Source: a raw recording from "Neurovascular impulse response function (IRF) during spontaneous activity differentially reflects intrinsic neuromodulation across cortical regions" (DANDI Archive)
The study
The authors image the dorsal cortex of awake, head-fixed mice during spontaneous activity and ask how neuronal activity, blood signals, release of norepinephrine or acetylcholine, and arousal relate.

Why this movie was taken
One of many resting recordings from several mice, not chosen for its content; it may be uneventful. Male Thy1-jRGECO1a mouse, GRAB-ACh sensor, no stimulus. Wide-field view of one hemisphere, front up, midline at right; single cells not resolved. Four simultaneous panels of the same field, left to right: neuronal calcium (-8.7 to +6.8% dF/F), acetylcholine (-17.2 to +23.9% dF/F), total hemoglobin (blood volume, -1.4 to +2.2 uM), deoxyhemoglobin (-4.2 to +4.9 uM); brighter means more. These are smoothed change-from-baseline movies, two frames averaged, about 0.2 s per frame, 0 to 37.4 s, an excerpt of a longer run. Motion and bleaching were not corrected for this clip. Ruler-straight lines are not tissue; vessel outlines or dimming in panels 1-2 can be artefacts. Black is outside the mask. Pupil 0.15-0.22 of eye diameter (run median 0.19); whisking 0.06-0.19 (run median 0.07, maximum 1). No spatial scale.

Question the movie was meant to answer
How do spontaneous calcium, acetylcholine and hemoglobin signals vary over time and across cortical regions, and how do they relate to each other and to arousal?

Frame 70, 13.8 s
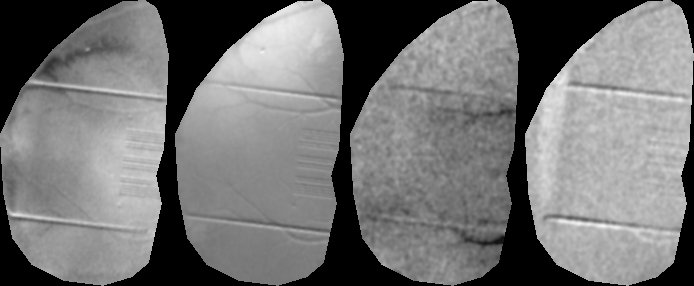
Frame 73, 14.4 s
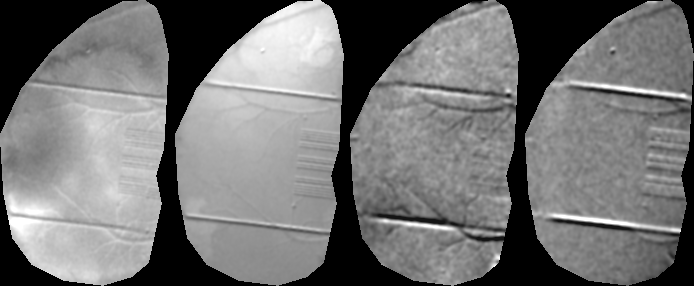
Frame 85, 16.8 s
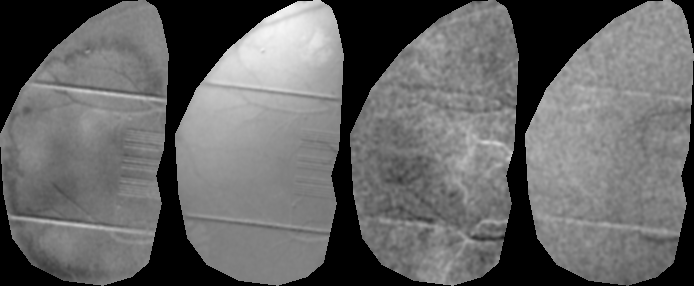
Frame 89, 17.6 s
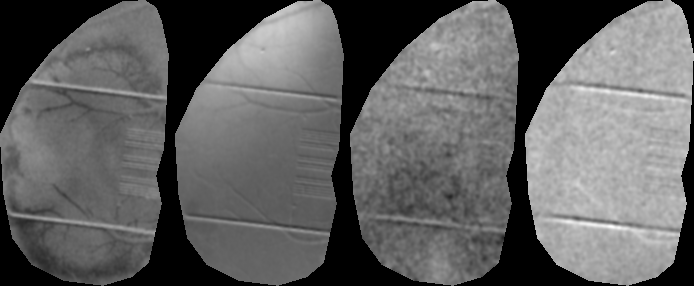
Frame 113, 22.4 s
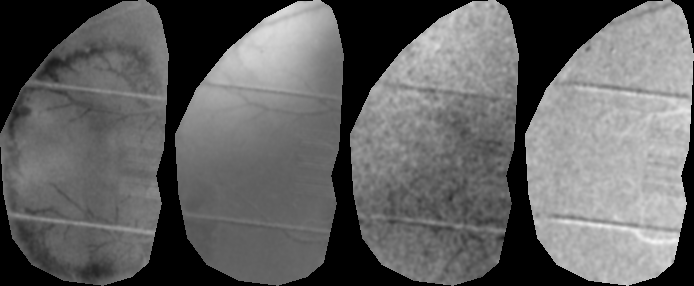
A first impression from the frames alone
Medial-central activity, not overall activity, may predict hemisphere-wide hyperemia. Seen: clear oversupply (total hemoglobin up, deoxyhemoglobin below baseline) follows calcium rises in medial-central cortex at about 14-15, 19.0, 25.2 and 35.8 s. The 19.0 s case is striking: a brief, narrow band plus a weaker posterior signal precedes a broad blood-volume rise at 20.0-20.2 s with little acetylcholine. Strong activity elsewhere gives little or no broad hyperemia: anterior-lateral at 5.8 s, sustained posterior and anterior-central at 27.4 s, frontal at 30.8 s. Established: hemodynamics have local and global parts. Inference: a medial network, or a subcortical drive that also recruits it, may trigger the global vascular part. This would explain why hemisphere-average calcium is unrelated to average blood volume while regional signals are coupled. Exceptions exist: the rises near 4.8 and 34.1 s lack a clear preceding medial event.

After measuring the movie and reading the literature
Side-cortex blood volume follows inner-back cortex activity
In 6 of 6 short clips from 4 resting mice, blood volume in the side of the cortex about half a second later tracked calcium activity in inner-middle cortex better than the side's own activity, but the back of the cortex did nearly as well and whisking explained part of the link, so a shared movement or arousal event is the likelier cause than control by inner cortex.

Blood volume over a resting mouse's dorsal cortex rises and falls largely as one sheet. The first reader proposed that these rises follow calcium in medial-central cortex rather than overall activity. First, what fails: a purely medial source is not supported, because posterior cortex predicts nearly as well in 4 of 6 clips, and causation cannot be tested here.

The named events are real. Medial calcium rises at about 14-15, 19.0, 25.2 and 35.8 s; total hemoglobin rises over 93-99% of the field while deoxyhemoglobin falls. But posterior cortex joins most of them, 2 of 7 large blood-volume peaks lack a clear medial event, and a medial peak at 27.6 s goes with a fall. Across clips, blood volume rose after only 57% of moderate medial events.

I tested six clips from four mice. Calcium 0.4-0.8 s before the hemisphere's blood volume matches it best in medial and posterior cortex. With the medial region removed from the blood signal, medial calcium beats frontal and lateral calcium in 6 of 6 clips. Lateral blood volume follows medial calcium more than its own in 6 of 6, with intervals excluding zero in 4, and shifting the lateral patch seldom changes this. After 24 lateral calcium events with medial co-activation lateral blood volume rose (+0.43 SD); after 42 without it fell (-0.40 SD). Matching the lateral rise leaves a mean difference of 0.93 SD, but only 13 of 22 pairs are positive, and the medial weight in event regressions has an interval that includes zero.

Movement matters. Holding whisking constant weakens the medial link in 5 of 5 clips with traces, and whisking itself correlates with lateral blood volume (.18-.69). I therefore infer a shared movement or arousal event that engages a medial-posterior network and widens vessels broadly. Published work places arousal and limb-movement signals in this territory, describes a global hemodynamic part tied to pupil and names fidgets as a main source of spontaneous signals. Acetylcholine does not remove the relation.

Frame averaging and smoothing could blur the delay but not create the ordering; short, mostly pupil-selected excerpts could overweight arousal. Imperfect hemoglobin correction may contribute near zero and negative lags.

The nearest paper opened is PMC11209646; what remains is that regional calcium predicts blood volume elsewhere better than local calcium does. The source article was not found; only its abstract was read. Full runs with body-movement traces would decide whether anything remains beyond movement.

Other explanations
1) Ordinary local coupling with a broad HbT readout (about 22%). For: HbT of medial cortex correlates .94-.97 with global HbT in five clips; HbT left after removing the global signal follows calcium best in medial cortex (.50-.67 with its own calcium); lateral events with a larger own rise give larger HbT change (r .34, same as posterior .34 and medial .32). Against: the relation survives excluding the medial region and holds for lateral HbT alone.
2) Medial cortex, or a subcortical input recruiting it, triggers global dilation (about 10%). For: calcium leads by 0.4-0.8 s and the sign repeats. Against: posterior ties, two HbT peaks without a medial event, whisking shares the effect, no manipulation.
3) Imaging or processing artefact (about 8%). For: shading lines show residual motion; at -0.6 s the map is uniformly positive (to about .6) in 296a and 293, as an imperfect hemoglobin correction of calcium could give. Against: the medial pattern is at positive lags and repeats in four mice; lateral HbT is as large as medial in two mice (SD .54 vs .55, .68 vs .71), which stray light would not give (inference).
4) Acetylcholine as sole driver: adding the ACh signal leaves the medial partial correlation (+.19 to +.51). Norepinephrine was not recorded in these clips.

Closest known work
Nearest: PMC11209646 (passages opened). Wide-field voltage and hemodynamics; global signals follow pupil, strongest arousal correlations in medial limb sensory-motor and posterior parietal cortex, frontal hemodynamics dissociate from voltage. Same: territory, broad signal, frontal divergence. Left as new: regional calcium used to predict HbT elsewhere, and lateral HbT following medial-posterior more than its own calcium.
PMC4922613 (passages opened): hemodynamics as local plus global part, the global part following pupil; visual cortex, no calcium.
PMC8802326 (passages opened): review; fidgets drive much of spontaneous neural and blood signals.
PMC6284571 (passages opened): the spatial conversion of calcium to hemodynamics is poor when vascular signal is strong or activity weak; no region predicting the global signal in what I read.
PMC10592480 (passages opened): same indicator, correlation states; names global modulation as a further influence.
PMC12604857 (passages opened): type-I nNOS neurons affect bilateral HbT coherence; a different mechanism.

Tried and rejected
Measurements against or unstable: cross-validated lag models do not always rank medial first (posterior-lateral in 296a, fronto-lateral in 293 and 153, posterior in 110a). Joint kernel regression is collinear; the medial weight passes the shift null in 4/6 clips, and frontal weights swing from -0.20 to +1.25 uM per %. Patch ranking: in the main clip the best patches are posterior-lateral (.62 vs medial .60) and 110b is mixed. Medial beats mean calcium for lateral HbT with CI above 0 in only 4/6 clips. For frontal HbT in 296b, frontal calcium beats medial (.19 vs .12 at 0.6 s). Of all amplitude-matched medial events, HbT rose after only 57%, mean +0.24 SD. Lateral events with medial co-activation had a larger lateral rise (3.21 vs 2.61%), so the first comparison was not fully matched; matching is in a check. In 296a the event comparison is 1 vs 2 events. An onset table in a check used a faulty search and is not used. Swapped-clip r is -.29 to +.29, so single-clip values near .35 are only modestly above chance.
Processing: averaging two or three frames (0.2-0.3 s) and smoothing cannot create the regional ordering but blur lags; 28-42 s excerpts, mostly chosen where pupil varies, hold few events and may overweight arousal changes; detrending removes slow coupling, though the ordering of medial over lateral and frontal held under four detrendings. Display clipping is at most 0.3% at white. Regions are geometric, not atlas-registered.

